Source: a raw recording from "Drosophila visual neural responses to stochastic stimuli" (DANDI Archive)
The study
The authors image neurons of the motion-detection circuit in the optic lobe of living fruit flies during visual stimulation, and alter ion channel expression in single cell types to ask how the timing of excitatory and inhibitory inputs relates to the speed tuning of motion detection.

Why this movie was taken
It is one of many recordings, here from a female control fly with no manipulation listed, for comparison with flies whose Mi1 neurons were altered. Mi1 neurons, excitatory inputs to the direction-selective T4 cells, express GCaMP6f (brighter when calcium rises). One grey panel shows two-photon fluorescence (930 nm excitation). The clip was not chosen for its content and may be uneventful. It covers 59.69 s in 195 frames, each averaging 4 raw frames (13 Hz stated; the series header says 3 Hz, taken to be an error), so fast changes are blurred. Visual stimuli were used in the session, but their timing and type in this clip are not stored. Stored frames appear already motion-corrected, which can leave black margins and jumps; stripes or uniform flicker are probably stray stimulus light. Contrast is fixed; bleaching is uncorrected; scale is unknown; the picture may be rotated or mirrored. No structures are labelled.

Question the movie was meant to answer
Does calcium in unmanipulated Mi1 neurons change during the session, and if so where and how fast?

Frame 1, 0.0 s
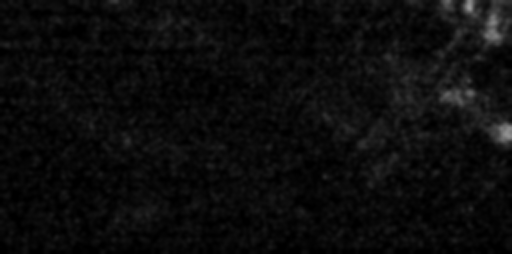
Mi1 neurons relay brightness increments to the fly's motion detectors. From other work, each visual column of the medulla holds one Mi1, with its cell body in the outer rind and an axon that arborises mainly in layers M1, M5 and M9/10. Light reduces glutamate release from L1 lamina neurons, which relieves inhibition through glutamate-gated chloride channels, so Mi1 depolarises, calcium enters and acetylcholine is released onto T4 dendrites in M10. This sign inversion is not made at one synapse alone: GABA-gated Rdl channels contribute, and removing the glutamate-gated channel from single downstream cell types does not abolish their light responses [PMC6845231]. T4 compares Mi1 excitation with differently timed inhibitory inputs, so the time course of Mi1 bears on speed tuning. In this unmanipulated fly, GCaMP6f asks when and where Mi1 calcium changes.

At the start, a few Mi1 compartments clustered at one side of the tissue carry clear GCaMP6f signal, while the rest of the field lies near background. The irregular swellings, with faint thin strands running between some of them, are probably synaptic arbors joined by axons, though the rounded patch at the edge could also be a cell body. One frame cannot separate high calcium from more sensor or more membrane in the focal plane. The dark region may likewise hold quiet Mi1 processes or none at all. This is therefore a baseline, not evidence of a response.

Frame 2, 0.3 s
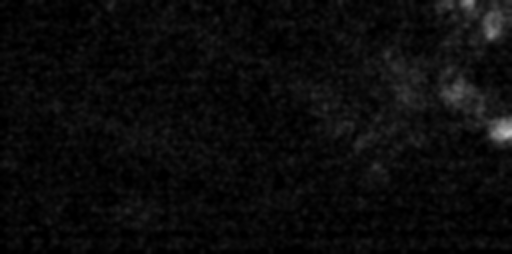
The Mi1 neurons do not show a clear calcium response over this third of a second. The compartment at the tissue edge carries somewhat more GCaMP6f signal, but the neighbouring Mi1 structures change shape rather than simply brightening. The middle arbor loses its compact bright spots and becomes broader and more diffuse, the thin strand above it fades, and the upper swelling shifts slightly and now has a dimmer centre.

Calcium entry should brighten a compartment while leaving its outline much the same, so these mixed changes probably mean that brain movement brought a slightly different depth of the same processes into focus. A small calcium rise in the edge compartment remains possible: GCaMP6f can brighten within tenths of a second, but a single step cannot separate that from movement. A rise that persists while the outlines stay stable would favour calcium.

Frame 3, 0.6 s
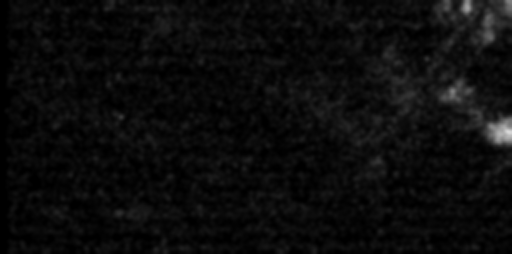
The Mi1 neurons still show no calcium response that can be separated from tissue movement. The middle arbor regains its compact bright spots and the thin strand above it reappears, undoing the change of the previous step. That reversal fits processes slipping out of the focal plane and back better than calcium entering and being cleared. The upper swelling meanwhile loses its ring-like outline, and signal appears beside it at the tissue edge, so the return to the earlier depth is probably incomplete.

The edge compartment stays the brightest and now looks broader, reaching further inward. Persistence keeps a local calcium rise possible, but the spreading outline weakens that reading, because calcium alone should brighten the same profile. A thin blank margin at the opposite side also suggests that registration has just corrected a sideways shift. The neighbouring Mi1 arbors do not brighten together, so there is no sign of a shared response to light.

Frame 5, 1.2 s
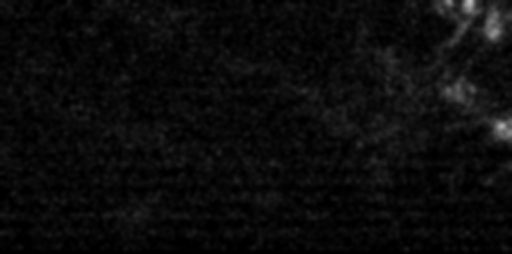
The Mi1 neurons again show a change of view rather than a clear calcium response. A thin process running from the upper swellings toward the middle arbor is lost in blur partway through, then returns sharper than before, while the upper swelling goes from diffuse to compact. Calcium has no reason to erase and then sharpen a neurite's outline, so the brain probably moved through the focal plane. The process is probably a Mi1 axon linking arbors in different medulla layers, now lying more nearly within the plane.

The edge compartment loses its broad profile and shrinks to a smaller patch with one bright spot. GCaMP6f could decay this quickly after calcium is cleared, but dimming alone should not redraw the outline, so the local rise considered earlier now looks less likely. The middle arbor also ends dimmer and more diffuse as the axon sharpens, which gives no sign of a shared light response.

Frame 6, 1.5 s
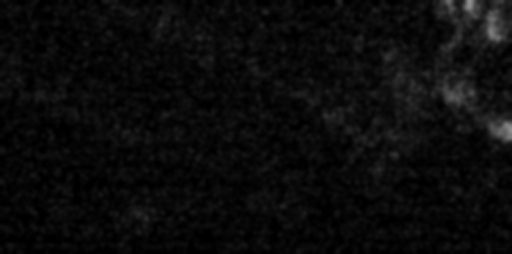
The Mi1 neurons still give no calcium response that stands apart from movement. The thin process that had just come into focus fades and looks bent, while the edge compartment loses its bright spot and broadens inward again, much as it did earlier. The middle arbor redistributes its signal into a wider, patchy profile. These mixed changes fit another slip in depth better than calcium clearing from the process while staying high in its neighbours.

The upper swelling beside the edge is now a crescent, with a brighter rim around a dim interior. GCaMP6f is largely kept out of the nucleus, so this could be a Mi1 cell body cut through its nucleus, although a looped terminal could look similar. If it is a cell body, the upper swellings may lie in the medulla rind, and the thin process, which I earlier called a link between arbors, could instead be a fibre running from a cell body into the medulla.

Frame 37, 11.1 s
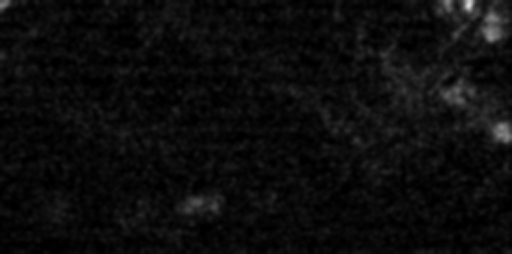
The Mi1 neurons have given a strong shared calcium response and returned to rest. At about 2.5 to 2.8 s the upper swellings at the border jump to roughly twice their GCaMP6f signal within about 0.3 s; they stay high until about 7.7 s, then settle back by about 8.6 s. The thin process doubles with them, a bright spot and other parallel processes become visible, and an arbor further inward brightens in bursts. Movement explains this poorly, because these structures rise together and stay high in their usual places while the edge compartment goes on pulsing. The steady stripes of stray light give way to irregular flicker over the same five seconds, so a visual stimulus was probably being shown. The parallel processes are probably Mi1 axons of neighbouring columns. The middle arbor brightens only briefly, with the strongest edge pulses.

A separate GCaMP6f-labelled structure emerges from about 9.8 s in the dark tissue far from the cluster, after the response has ended. It holds its place, but slow calcium entry and tissue carried into focus cannot be told apart, and a second patch enters at the opposite upper corner. The edge compartment's brightening at 10.5 s, over within about 0.6 s, belongs to its repeated pulsing. Those pulses come with sideways shifts of the tissue, so they are probably movement.

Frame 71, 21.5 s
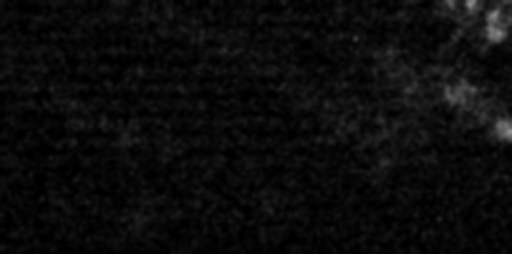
The Mi1 neurons respond strongly a second time and are again at rest by 21.5 s. From about 12.6 s the upper swellings and thin process rise to roughly double their resting GCaMP6f signal, together with the bright spot, the parallel processes and the arbor further inward, and the rise ends at about 17.5 to 18.2 s. The stray light again flickers irregularly over the same period, about 10 s after the first episode, so a repeated visual stimulus driving calcium into Mi1 is the likely cause. The middle arbor brightens by only about a tenth.

The distant structure follows a different course. It peaks at about 12 s, before this response begins, and is gone by 16 s; a rounder patch further out along the same side rises as it fades, peaks at about 13.5 to 15 s and is lost by about 19 s. Their mismatch with each other and with the response argues against both being driven by this stimulus. Tissue passing slowly through focus could reveal them in turn, but local calcium changes are not excluded. The edge compartment keeps pulsing, including a modest pulse at 20.3 to 20.6 s, whether or not the other Mi1 arbors are active, and it shifts sideways as it does so.

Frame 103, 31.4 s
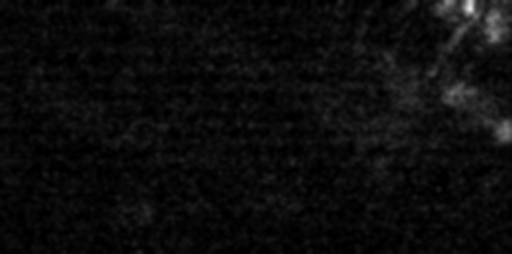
The Mi1 neurons respond a third time, at the expected 10 s interval. The upper swellings roughly double at about 23.1 s, half a second after the stray light starts to flicker, and the thin process, bright spot and inward arbor brighten with them. This response sags from 24.0 s although the flicker lasts until about 27.5 s. Adaptation or a changing stimulus could cause the sag; movement is a poorer explanation because the structures fade in place while the edge compartment continues its own pulses.

After the response ends, the process and the upper swelling it joins climb again from about 29 s, so that both carry more GCaMP6f signal at 31.4 s than at 21.5 s. The stray light is still steady, so this smaller rise is not explained by the inferred stimulus. It could be spontaneous calcium in one neuron or a change of depth, since the bends in the process alter from moment to moment. The edge compartment flares and widens inward at 30.2 to 30.5 s, then falls back by 30.8 s, with the sideways tissue shift seen at its other pulses.

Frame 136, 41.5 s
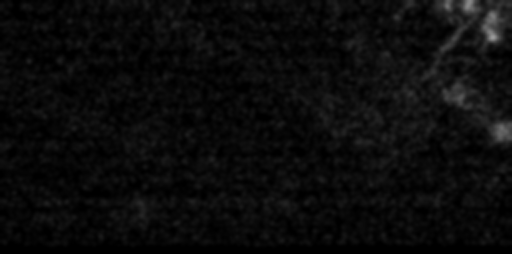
The Mi1 neurons give a fourth response and then fall back to rest. The upper swellings, already somewhat raised, brighten further from about 32.6 s and peak near 32.9 s; the thin process sharpens and brightens, and neighbouring parallel processes appear. The upper swellings stay above rest until about 37.5 s, the same five seconds over which the stray light flickers. The inward arbor rises only weakly this time. Repetition every 10 s supports calcium driven by a visual stimulus, while the unequal strength of inward and border arbors could reflect different stimuli, different layers or a slightly different depth.

At 41.5 s the upper swellings joined to the process are about a quarter to a third dimmer than at 31.4 s, so the smaller rise present then did not last. The middle arbor is also slightly dimmer. The thin process is straighter and traceable further toward the middle arbor, probably because more of it lies in focus. The edge compartment flares again at 40.3 to 40.6 s, with a blank margin marking a corrected sideways shift, and falls back by 40.9 s. Such flares recur during rest and response alike, favouring brain movement.

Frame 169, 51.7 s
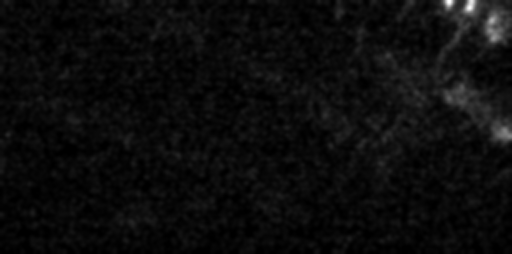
The Mi1 neurons give a fifth shared calcium response, one of the clearest. At about 42.5 s the upper swellings double within roughly 0.3 to 0.6 s and the thin process brightens strongly. The inward arbor and the diffuse arbor beside the process follow about a second later and stay raised until about 47.5 s. The stray light flickers over the same five seconds, and the interval from the previous episode is again 10 s, so a visual stimulus is the likely driver. The later rise of the inward arbors could reflect different Mi1 columns or layers receiving the stimulus at different times. The edge compartment continues to pulse at its own pace, and the middle arbor barely follows.

A briefer change comes at rest: the edge compartment peaks at 50.8 s as two upper swellings brighten, and the swellings brighten again at 51.7 s without it. The stray light is then mostly steady, so this is not clearly part of the stimulus response. The edge compartment widens and a sideways shift is corrected at the same moment, which favours movement, but a short spontaneous calcium rise in the two swellings is possible. By 51.7 s the thin process is kinked and faint signal joins the middle arbor to the edge compartment, consistent with a changed depth.

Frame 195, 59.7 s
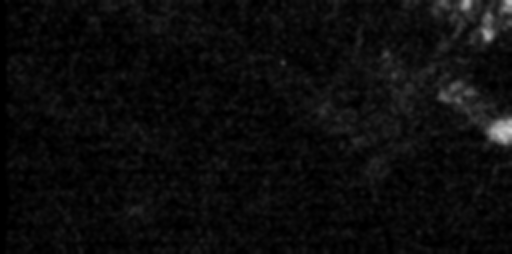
The Mi1 neurons make a sixth calcium response and end the recording at rest. The upper swellings rise from about 52.3 s, peak near 52.9 s and remain raised, unevenly, until about 57.2 s; the thin process and the inward arbor brighten only modestly. The stray light flickers over the same period, completing a regular pattern of about five seconds of response and five of rest. This timing is what a repeated visual stimulus acting on Mi1 would produce, and ordinary brain movement would not be expected to keep it.

Movement continues at rest on its own, faster cycle. The edge compartment is bright at 58.2 s, shrinks and dims to a low at 59.1 s, then recovers over about 0.6 s, as the middle arbor shows its separate bright spots further inward again and the upper swelling is displaced. The blank margin at 59.7 s marks a corrected sideways shift, as at nearly every earlier pulse. Contraction of muscles in the head is a possible cause. The two upper swellings at the border are dimmer than at 51.7 s and back near their starting level, so calcium has not built up across the repeated responses.

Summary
From other work, Mi1 neurons depolarise when light increases and release acetylcholine onto T4 dendrites, where their timing helps shape motion tuning. Here GCaMP6f shows part of this population: swellings that are probably synaptic arbors, and thin parallel processes that are probably columnar axons, clustered at one side of the tissue.

Calcium rises together in many of these structures six times, at about 2.5–7.5, 12.5–17.5, 22.5–27.5, 32.5–37.5, 42.5–47.5 and 52.5–57.5 s. The upper swellings and thin process brighten to about 1.4–2.4 times rest and return to near rest between episodes. In the same five-second windows the steady stripes of stray light give way to irregular flicker, so these are probably responses to a visual stimulus. Within them, brighter stray light is followed about 0.3 s later by brighter upper swellings.

The edge compartment behaves differently. It pulses about every 1.7 s throughout, during rest and response, widening as it brightens; nearly every pulse coincides with a sideways shift of the tissue. This is probably rhythmic brain movement. Its level between pulses falls by about a fifth over the first half, without a lasting rise. A distant labelled structure appears from about 9.8 s, peaks near 12 s and is gone by 16 s.

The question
Yes. Calcium in unmanipulated Mi1 neurons changes repeatedly. The upper swellings, thin processes and an inward arbor respond most clearly; the middle arbor changes by only a few per cent, and the edge compartment mainly follows movement. The upper swellings rise within about 0.3–0.6 s, close to the sampling limit, and fall over about one second after the stimulus window. Comparing frames taken between edge pulses still gives a rise of about 1.4–1.75-fold in the upper swellings, in unchanged positions, so movement does not explain it. Exact latency, the stimulus shown and responses to single flickers are undetermined, because timing is inferred from stray light and fast changes are averaged. Some upper swellings reach the top of the display range, so their peaks are underestimated.

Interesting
1. Response shape differs between episodes: the third sags within about a second and a half, while in the fifth the inward arbor stays bright for about four seconds. Different stochastic stimuli, adaptation or different visual positions could explain this. I am confident in the shared responses, less in why they differ. The stored stimulus trace aligned to unaveraged frames would decide.

2. The edge compartment pulses about every 1.7 s, somewhat higher during the stimulus windows. I am confident that movement is the main cause, but not of its source; head muscles are a guess, and a faster rhythm aliased by slow sampling is possible. A small calcium response may add to it. A calcium-insensitive red marker and faster sampling would separate these.

3. The distant structure brightens before the second response, and a rounder patch further out follows as it fades. Neither repeats as strongly. A slow passage through focus or local calcium changes could explain them, and I cannot choose. Volumetric imaging with a structural marker would test it.

